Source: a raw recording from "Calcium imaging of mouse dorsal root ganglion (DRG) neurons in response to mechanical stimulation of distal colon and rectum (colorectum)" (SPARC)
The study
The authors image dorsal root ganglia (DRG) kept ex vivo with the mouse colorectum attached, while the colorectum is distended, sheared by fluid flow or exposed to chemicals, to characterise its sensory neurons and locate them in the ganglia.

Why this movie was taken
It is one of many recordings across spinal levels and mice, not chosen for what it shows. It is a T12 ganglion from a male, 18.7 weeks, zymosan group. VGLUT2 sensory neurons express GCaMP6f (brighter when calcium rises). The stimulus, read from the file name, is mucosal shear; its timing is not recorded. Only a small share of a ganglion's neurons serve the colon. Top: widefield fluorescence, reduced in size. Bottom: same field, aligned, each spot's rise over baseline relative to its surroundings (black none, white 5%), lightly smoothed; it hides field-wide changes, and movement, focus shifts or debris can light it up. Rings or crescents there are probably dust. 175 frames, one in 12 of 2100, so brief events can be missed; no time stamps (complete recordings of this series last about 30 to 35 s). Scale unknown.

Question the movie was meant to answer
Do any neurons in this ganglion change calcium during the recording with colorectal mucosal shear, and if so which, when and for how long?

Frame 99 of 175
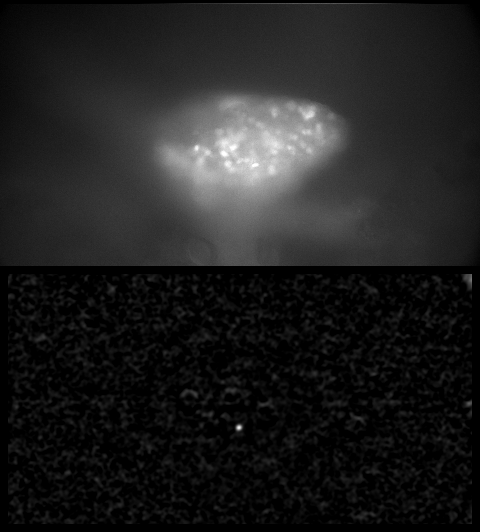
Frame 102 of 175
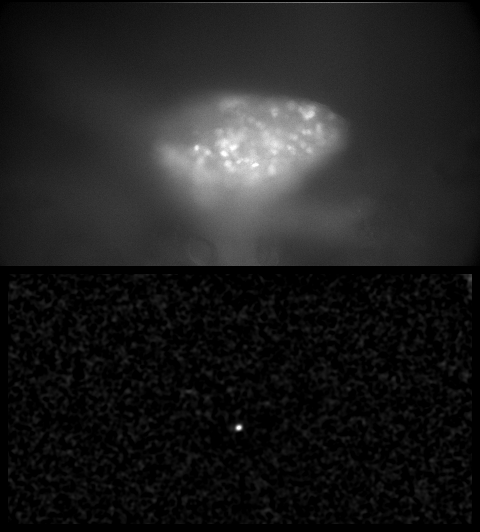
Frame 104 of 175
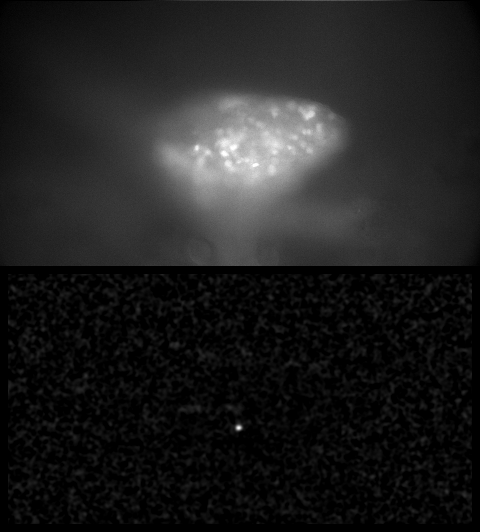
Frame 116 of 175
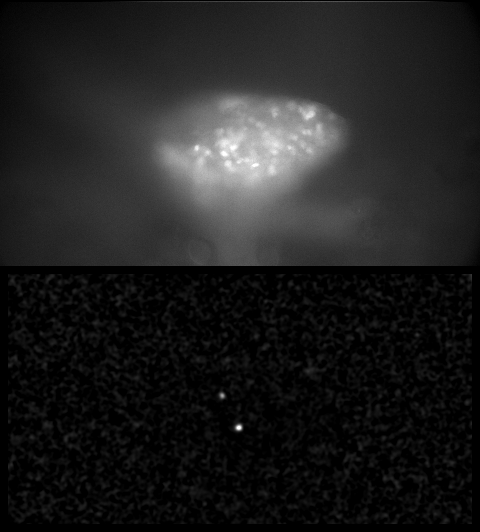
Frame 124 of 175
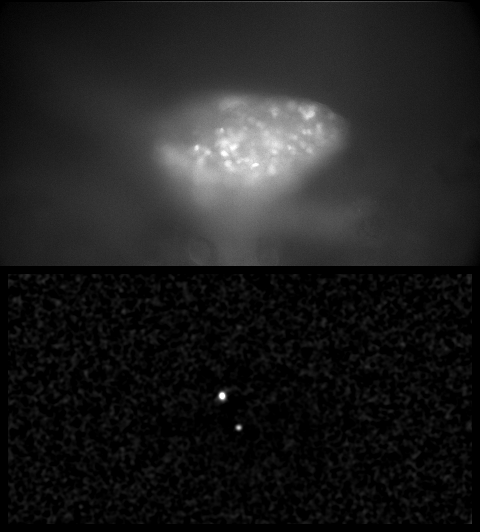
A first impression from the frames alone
A lower central neuron has a long, multi-phase calcium response, then returns fully to rest. Frames: a filled, soma-sized spot appears at frames 81-82. It reaches the map ceiling by frame 100, dims near 104-110, is bright again at 115-116, then fades and is lost by about frame 150. Earlier notes put the fluorescence itself near 7% at both peaks and 4% in the lull. Knowledge: somatic GCaMP6f rises follow calcium entry during spikes, and mucosal afferents are usually described as giving brief bursts to stroking. Inference: a response of about 12-14 s (if the recording lasts 30-35 s) with a lull needs renewed spiking, so it suggests continuing flow, zymosan sensitisation or spontaneous bursting. It answers the movie's question directly, but stimulus timing is missing.

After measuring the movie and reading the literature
One neuron's long, wavering calcium response, cause unproven
In one recording named for fluid flow along the colon lining, one sensory neuron in a mouse T12 ganglion raised its calcium for about 12-14 seconds in at least two waves and returned to rest, and it stayed silent in one companion recording named for colon stretching; whether the flow caused it is not shown.

What cannot be said comes first. There is no flow log, repeat trial, no-flow recording or usable saline shear control, so the cause of this response is untested. The claim concerns one soma in one movie.

That soma, in the lower centre of the T12 ganglion, does what the first reader described. It is flat for 60 frames (0.03 ± 0.29%), climbs from frame 82, peaks at 6.1% near 101, sags to 3.6% at 106-109, peaks again at 6.35% near 116 and is back at zero by 145-150: about 12-14 s. It is not movement. The ring is nearly flat, 86 other bright spots average within 0.7%, and regression leaves peak, lull and peak. In the one distension movie of the same field, with larger tissue steps, the soma stays at or below 0.45%. I measured the fluorescence panel, so the smoothed map did not create the waves; keeping one frame in twelve only hides single spikes.

The lull and re-rise require renewed calcium entry, most simply spikes: single-spike transients last about 1.3 s in PMC7991386, where shear spikes are usually below 2 Hz. An irregular low-rate train would look like this. If flow drove it, shear without distension would make it a mucosal afferent by that paper's rule.

Whether flow drove it is open. Three companion shear movies step near frames 30 and 140 and this one at 32 and 138, but with 11 steps that match has a chance probability of 0.09. On this timing the cell starts 10 s late and begins its last decay before the flow ends. Against a flow cause stand a possible small event at 61-66, a second soma starting at about 109 and staying high, and activity before inferred onset in other shear movies. The best look-alike, in 1 of 3 other shear movies, has small events before flow too. Three rises followed movement steps at 79, 87 and 114, but four earlier steps gave none and the upstrokes are not significantly locked (P = 0.15). I put flow-driven firing at about 50% and spontaneous bursting at about 40%. Zymosan sensitisation is untested.

Shear responses of single T12-S1 somata are the subject of PMC7991386, and of PMC6513768 for L5-S1. The 'brief burst' of mucosal afferents (PMC6288476) describes stroking, not sustained flow, so the contrast is partly one of stimuli. What remains new is only the late, wavering time course of one cell: a sound observation of modest interest.

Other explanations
1. Spontaneous or ongoing bursting, not caused by flow, about 40%. For: no lock to inferred flow onset; asynchronous starts (82, about 109); possible event at 61-66; somata active before inferred onset in 20200609 and 20200515; a distension-movie cell that starts at 80-81 and stays up through a pressure gap. Against: this soma was quiet in all 175 distension frames and in frames 1-60 here. The cell may also not be colonic.
2. Zymosan sensitisation as the reason for length, about 15% (can coexist). Untested: no T12 saline shear movie.
3. Secondary movement or contraction driving the cell, about 15% (can coexist). For: rises of 1.9, 2.2 and 1.4% follow steps at 79, 87 and 114. Against: 4 of 4 steps at 17-45 gave no rise (-0.13 to 0.22%); 71, 103 and 138 were followed by falls; upstrokes (81, 88, 98, 111) are not significantly close to steps (P = 0.15); larger distension steps gave none.
4. Movement, focus or debris artefact, below 2%.
5. A single slow calcium transient, below 3%: cannot give lull and re-rise.
6. Damage or overload, below 2%: it returned to rest.

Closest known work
Nearest, opened: PMC7991386. Same preparation, reporter, stimulus and ganglia; shear-evoked low-rate trains in single somata. Left as new: only this cell's late, multi-wave time course in a zymosan mouse.
PMC6513768 (opened): same method, L5-S1; Fig. 3C is captioned as responses to luminal shear flow; 29% of L6 afferents mucosal; only 7 of 791 cells in L5. No duration analysis found.
PMC6288476 (opened at passages): mucosal afferents generally silent at rest, brief burst to light stroking, insensitive to distension. Differs: a 12-14 s response, but to a stimulus that probably lasted longer than a stroke.
PMC3791392 and PMC12401814: search results only, not opened.

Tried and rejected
Movement or focus as source (ring, regression, registration, flat trace under larger distension steps): rejected.
Bleed from the upper soma (222,130): rejected; it starts later, 36 px away.
Dating flow from this movie alone: rejected; 11 steps, chance P = 0.09.
Locking of upstrokes to movement steps: not supported, P = 0.15.
20200515 L5 as negative control: rejected; few colorectal cells, and one weak active soma found on rechecking (my earlier 'no active spot' was too strong).
The 20200609 soma as clean replication: downgraded; it has pre-flow events.
Most bright map spots of 20200322: follow movement.
The 61-66 bump as a firm event: not accepted.
A check stopped with an error at the fifth movie (different panel layout); finished in a check.

